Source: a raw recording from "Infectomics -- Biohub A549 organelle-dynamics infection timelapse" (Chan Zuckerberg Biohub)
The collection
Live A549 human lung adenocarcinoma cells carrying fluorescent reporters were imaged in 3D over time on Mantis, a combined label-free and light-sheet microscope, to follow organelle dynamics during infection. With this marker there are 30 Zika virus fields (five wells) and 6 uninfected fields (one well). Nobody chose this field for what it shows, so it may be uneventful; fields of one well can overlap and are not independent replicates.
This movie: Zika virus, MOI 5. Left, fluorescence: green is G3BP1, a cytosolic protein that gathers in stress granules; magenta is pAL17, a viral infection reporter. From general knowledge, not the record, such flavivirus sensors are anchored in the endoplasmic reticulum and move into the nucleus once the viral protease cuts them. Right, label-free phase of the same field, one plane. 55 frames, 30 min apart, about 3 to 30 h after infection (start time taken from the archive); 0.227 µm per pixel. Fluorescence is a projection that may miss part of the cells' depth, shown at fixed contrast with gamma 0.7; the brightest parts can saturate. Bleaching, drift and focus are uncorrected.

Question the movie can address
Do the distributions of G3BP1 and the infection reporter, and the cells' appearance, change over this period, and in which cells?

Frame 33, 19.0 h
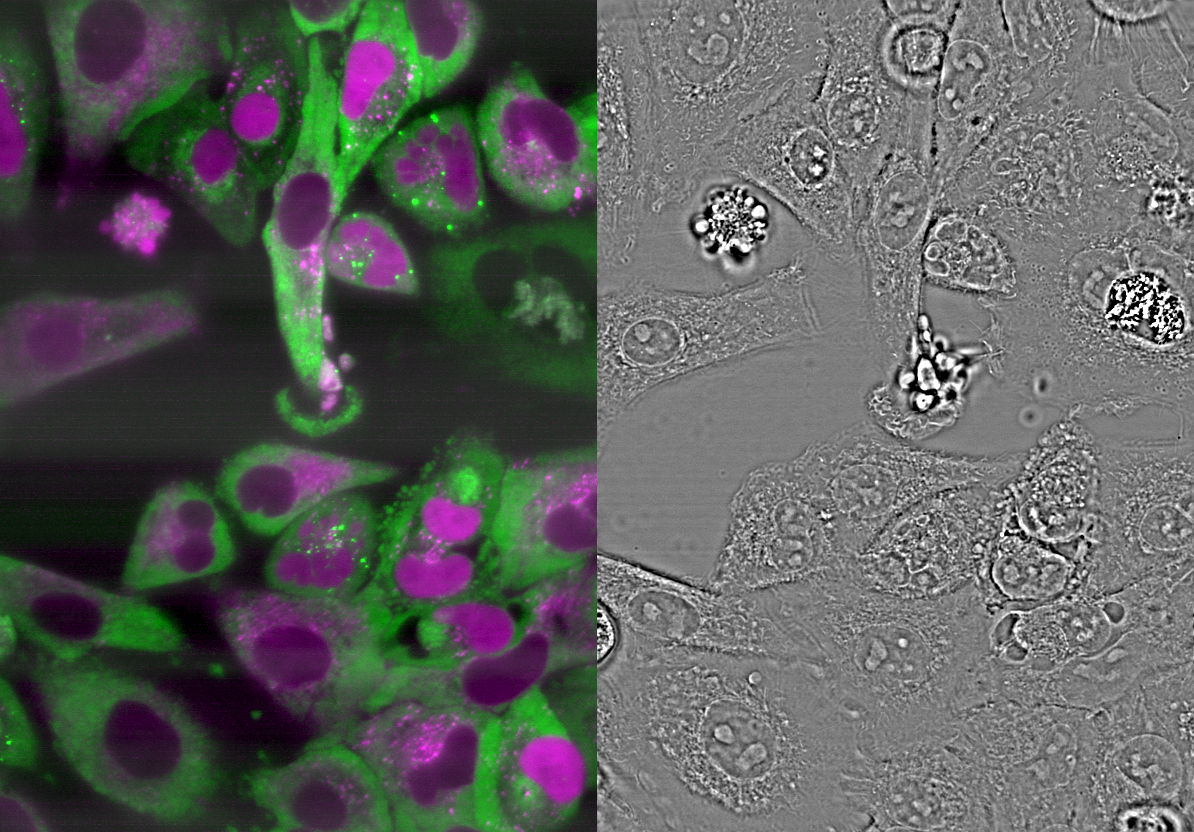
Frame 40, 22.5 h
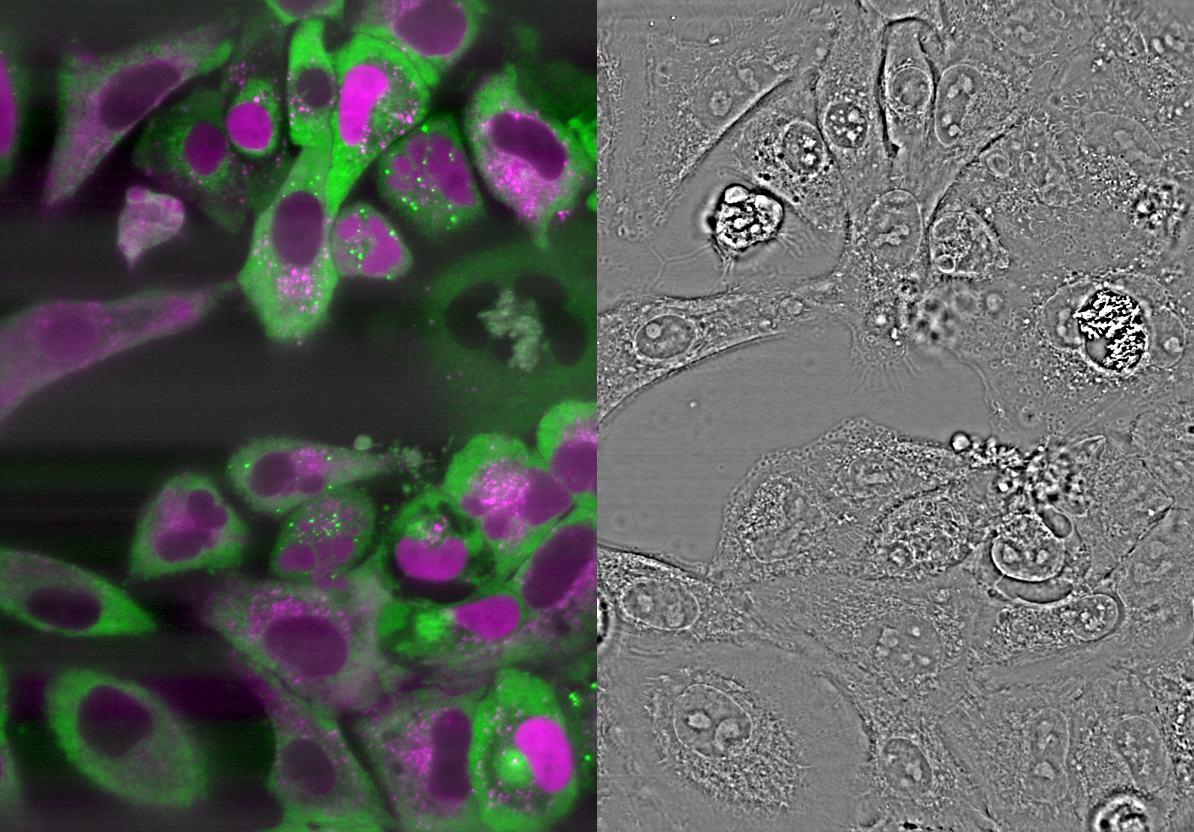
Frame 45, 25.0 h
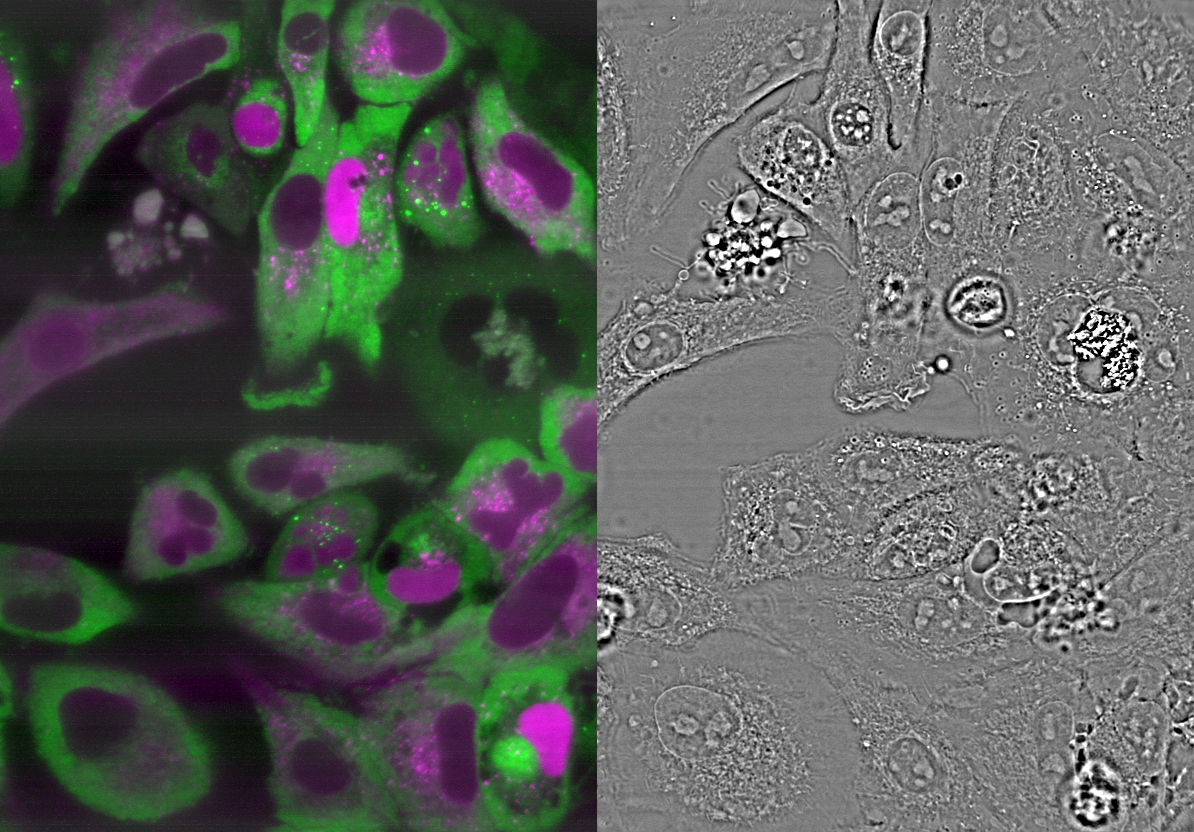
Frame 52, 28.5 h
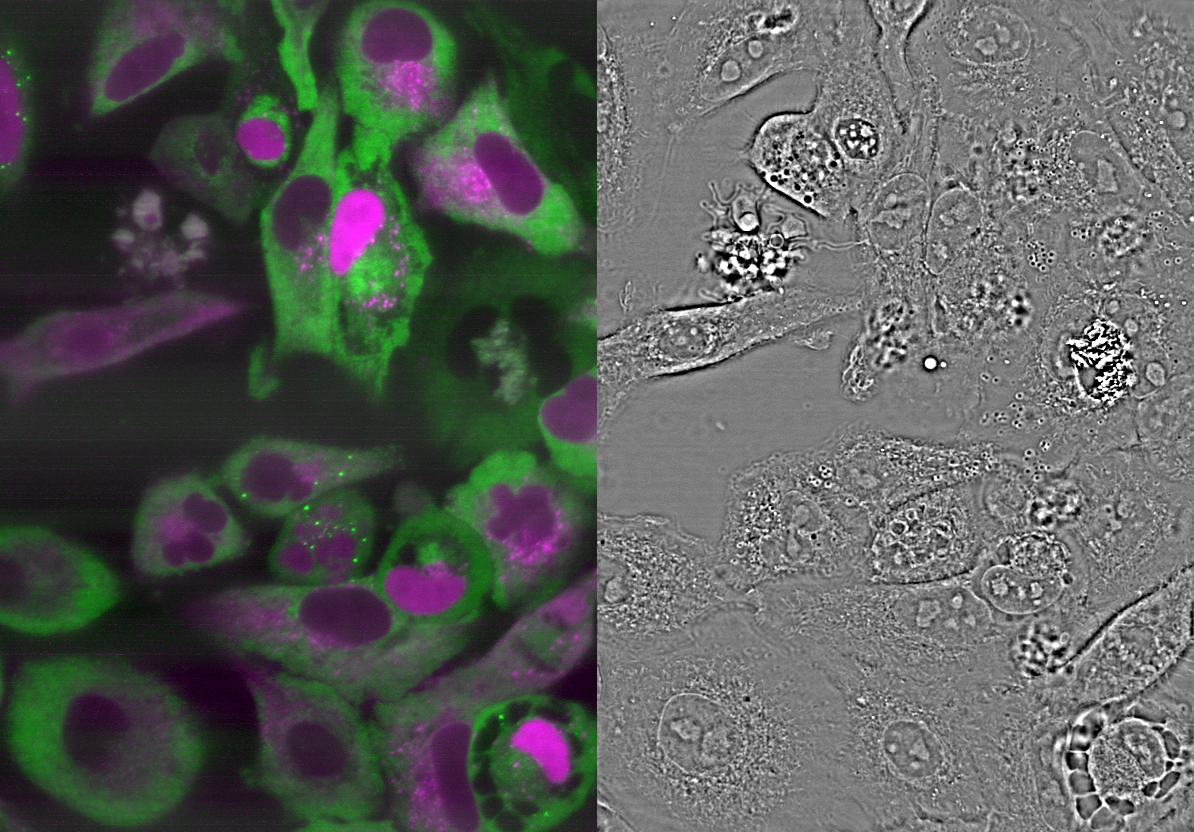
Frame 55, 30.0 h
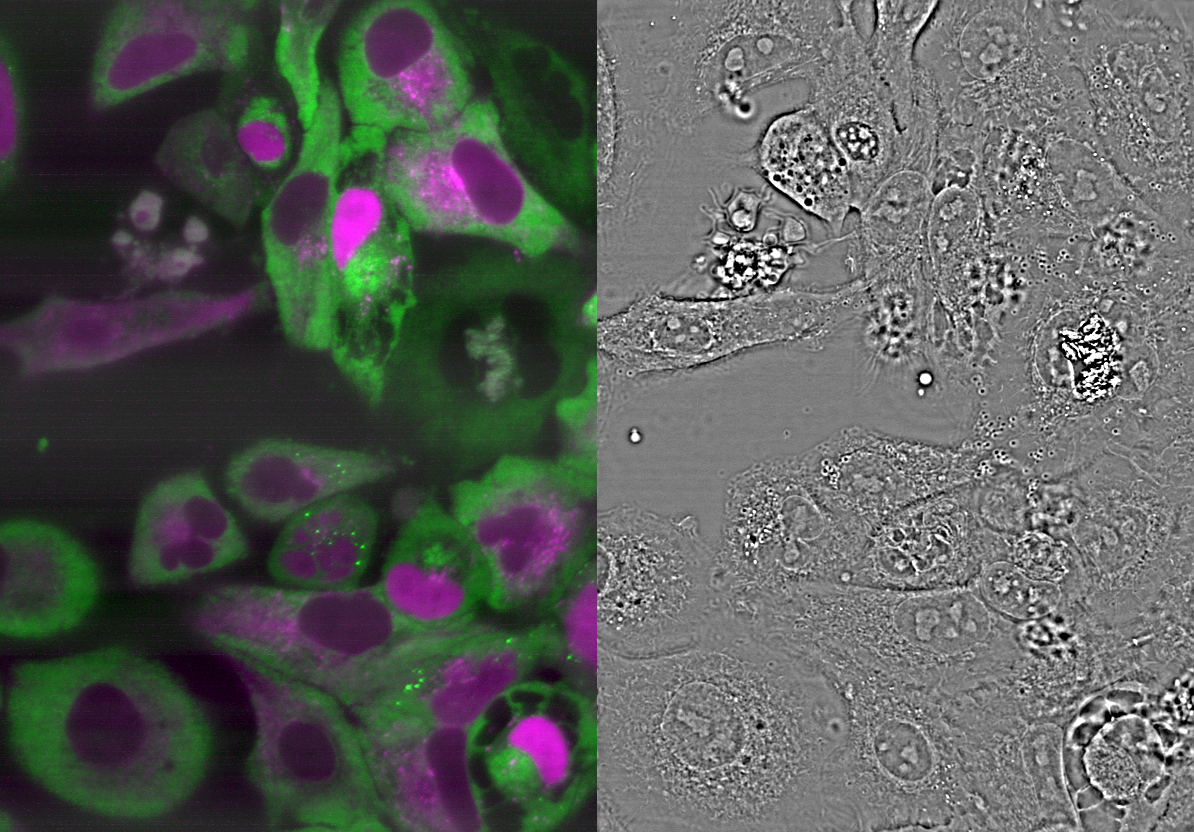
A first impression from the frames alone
Perinuclear G3BP1 ball dims within one frame and then partly rebuilds. The ball sits in a nuclear hollow, is very bright to 27.5 h, is much paler by 28.0 h at a similar size, and regains signal by 30.0 h while the nucleus stays filled. This size of ball persisting while its G3BP1 content changes suggests a lasting compartment that G3BP1 enters and leaves, or a reversible condensate. It is hard to explain by cytosol squeezed between vacuoles alone, unless the ball moved partly out of the imaged depth.

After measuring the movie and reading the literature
Infected cell's G3BP1 ball dims, partly refills
In one Zika-infected cell, a ball of the stress-granule protein G3BP1 beside the nucleus lost about two-thirds of its projected signal within an hour as small bright dots appeared, then regained part of it, while the structure holding it stayed visible.

The test that would settle this, G3BP1 summed through the 3D stack, could not be run; nor were an inert protein, viral RNA stain or second granule marker available. What follows is from a projection that may miss part of the cell.

Late in infection this cell's reporter-filled nucleus curves around a granular domain some 10 micrometres across, ringed by vacuoles. G3BP1 builds up there from about cytosol level at 21.5 h to nearly four times that at 27.5 h, before and after vacuoles form, so squeezed cytosol is a poor explanation.

The dimming is real in the projection: -54% at 28.0 h, -71% at 28.5 h, then back to about 55% by 30 h; saturation beforehand makes this an underestimate. Nuclear reporter, rim cytosol and the rest of the field stay steady, and the domain remains in phase. The structure therefore outlasts its G3BP1 signal, as the first reader said.

At the same frame, bright puncta appear in the rim (0-2 before, 5-8 after at the stricter cut) and the ball turns grainy. This suggests redistribution into stress-granule-like condensates.

Perinuclear G3BP1 balls occur in 4 of 4 other infected movies and not in the one uninfected movie viewed. Ball loss as puncta appear was measured in two cells, this one and one in well C6, both chosen because they showed it. The C6 ball ends darker than cytosol with its outline still visible. D5 and C5 show break-up into grains by eye. A second C6 cell gives no clear switch, and B6 shows no event. Refilling after a large drop was seen in one of six cells followed.

Several measurements speak against a simple switch. Gain outside is about 28% of the loss. The C6 ball was falling before puncta appeared and earlier coexisted with granules for hours. At a loose cut the rim counts hardly change. The segmented nucleus shrinks 18% by 29 h and returns, and a third ball dips 23%, so a change in height could contribute.

The nearest paper opened, in fixed A549 cells (PMC10830107), finds stress granules in 10% of Zika-infected cells and no G3BP1 enrichment in replication organelles. Live ER imaging places Zika's main replication compartment where this ball sits (PMC10754076). I found no report of G3BP1 leaving and re-entering such a compartment. Exit and return remain the favoured but untested reading.

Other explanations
1. Ball partly left the projected depth, or the cell changed height (about 0.25). For: the archive's projection may not span the cell; nuclear area falls 18% by 29.0 h and returns; a third ball dips 23%; loss is not matched outside. Against: nuclear intensity, rim cytosol and phase domain steady; the reporter vesicle in the ball stays visible; grains appear inside the ball; in C6 the ball turns darker than cytosol with its outline in view.
2. Cytosol squeezed between vacuoles (about 0.05). Against: ball 3-4 times brighter than the rim, precedes vacuoles, dims while they stay; in C6 outlasts them.
3. Bleaching or illumination (<0.03). Against: field and second ball steady, signal returns.
4. Dying cell leaking G3BP1 (about 0.05). For: vacuolated cell. Against: nucleus filled, rim unchanged, ball refills.
5. Loss or quenching of the fluorescent reporter in place (about 0.07). For: little gain outside. Against: simultaneous puncta, return within 1.5 h.

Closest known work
Nearest: PMC10830107 (opened): fixed A549 RNase L-knockout cells, 24 h, ZIKV MOI 10; 10% of infected cells contain stress granules, and G3BP1 did not enrich in viral replication organelles. Same virus and parental line. Differs: fixed, no time course, and no G3BP1 enrichment in replication organelles. That could fit an emptied state or contradict the identity proposed here; its fig. 6B should be looked at.
PMC10754076 (opened): live imaging of ZIKV clustering ER into perinuclear main replication compartments (50-300 square micrometres) with NS proteins and dsRNA. Same place and size class as this ball (about 10 micrometres across, read off); G3BP1 not followed in the passages read.
PMC6613768 (opened, passages): ZIKV relocalises stress-granule proteins and is proposed to sequester them for replication; G3BP1 supports infection. No exit and return in the passages read.
PMC8857493 (abstract only): flavivirus recruits VCP-NPL4 to disassemble stress granules.
PMC12282152 (abstract only): an arterivirus recruits G3BP1 to replication sites.
Oscillating stress granules in hepatitis C are recalled from memory only; a check did not return that paper.
Left as new: the live sequence of a perinuclear G3BP1 ball dimming as puncta appear and, in one cell, partly refilling.

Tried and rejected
First automatic ball script failed when the nucleus had no usable concavity; replaced in a check. Spot counts in a check (6-18 before the drop, 8-19 after) do not separate, probably because neighbours were included; stricter counts in a check do. The stricter cuts were chosen after seeing the frames. Tracking in D5 and C5 locked on wrong objects; those numbers are discarded and the cells described by eye. Field-wide dimming and bleaching were tested and rejected; a change in cell height was not excluded. Cells in other wells were picked by eye, not sampled. One of four uninfected movies was opened, at six frames. The 3D stack was not available.

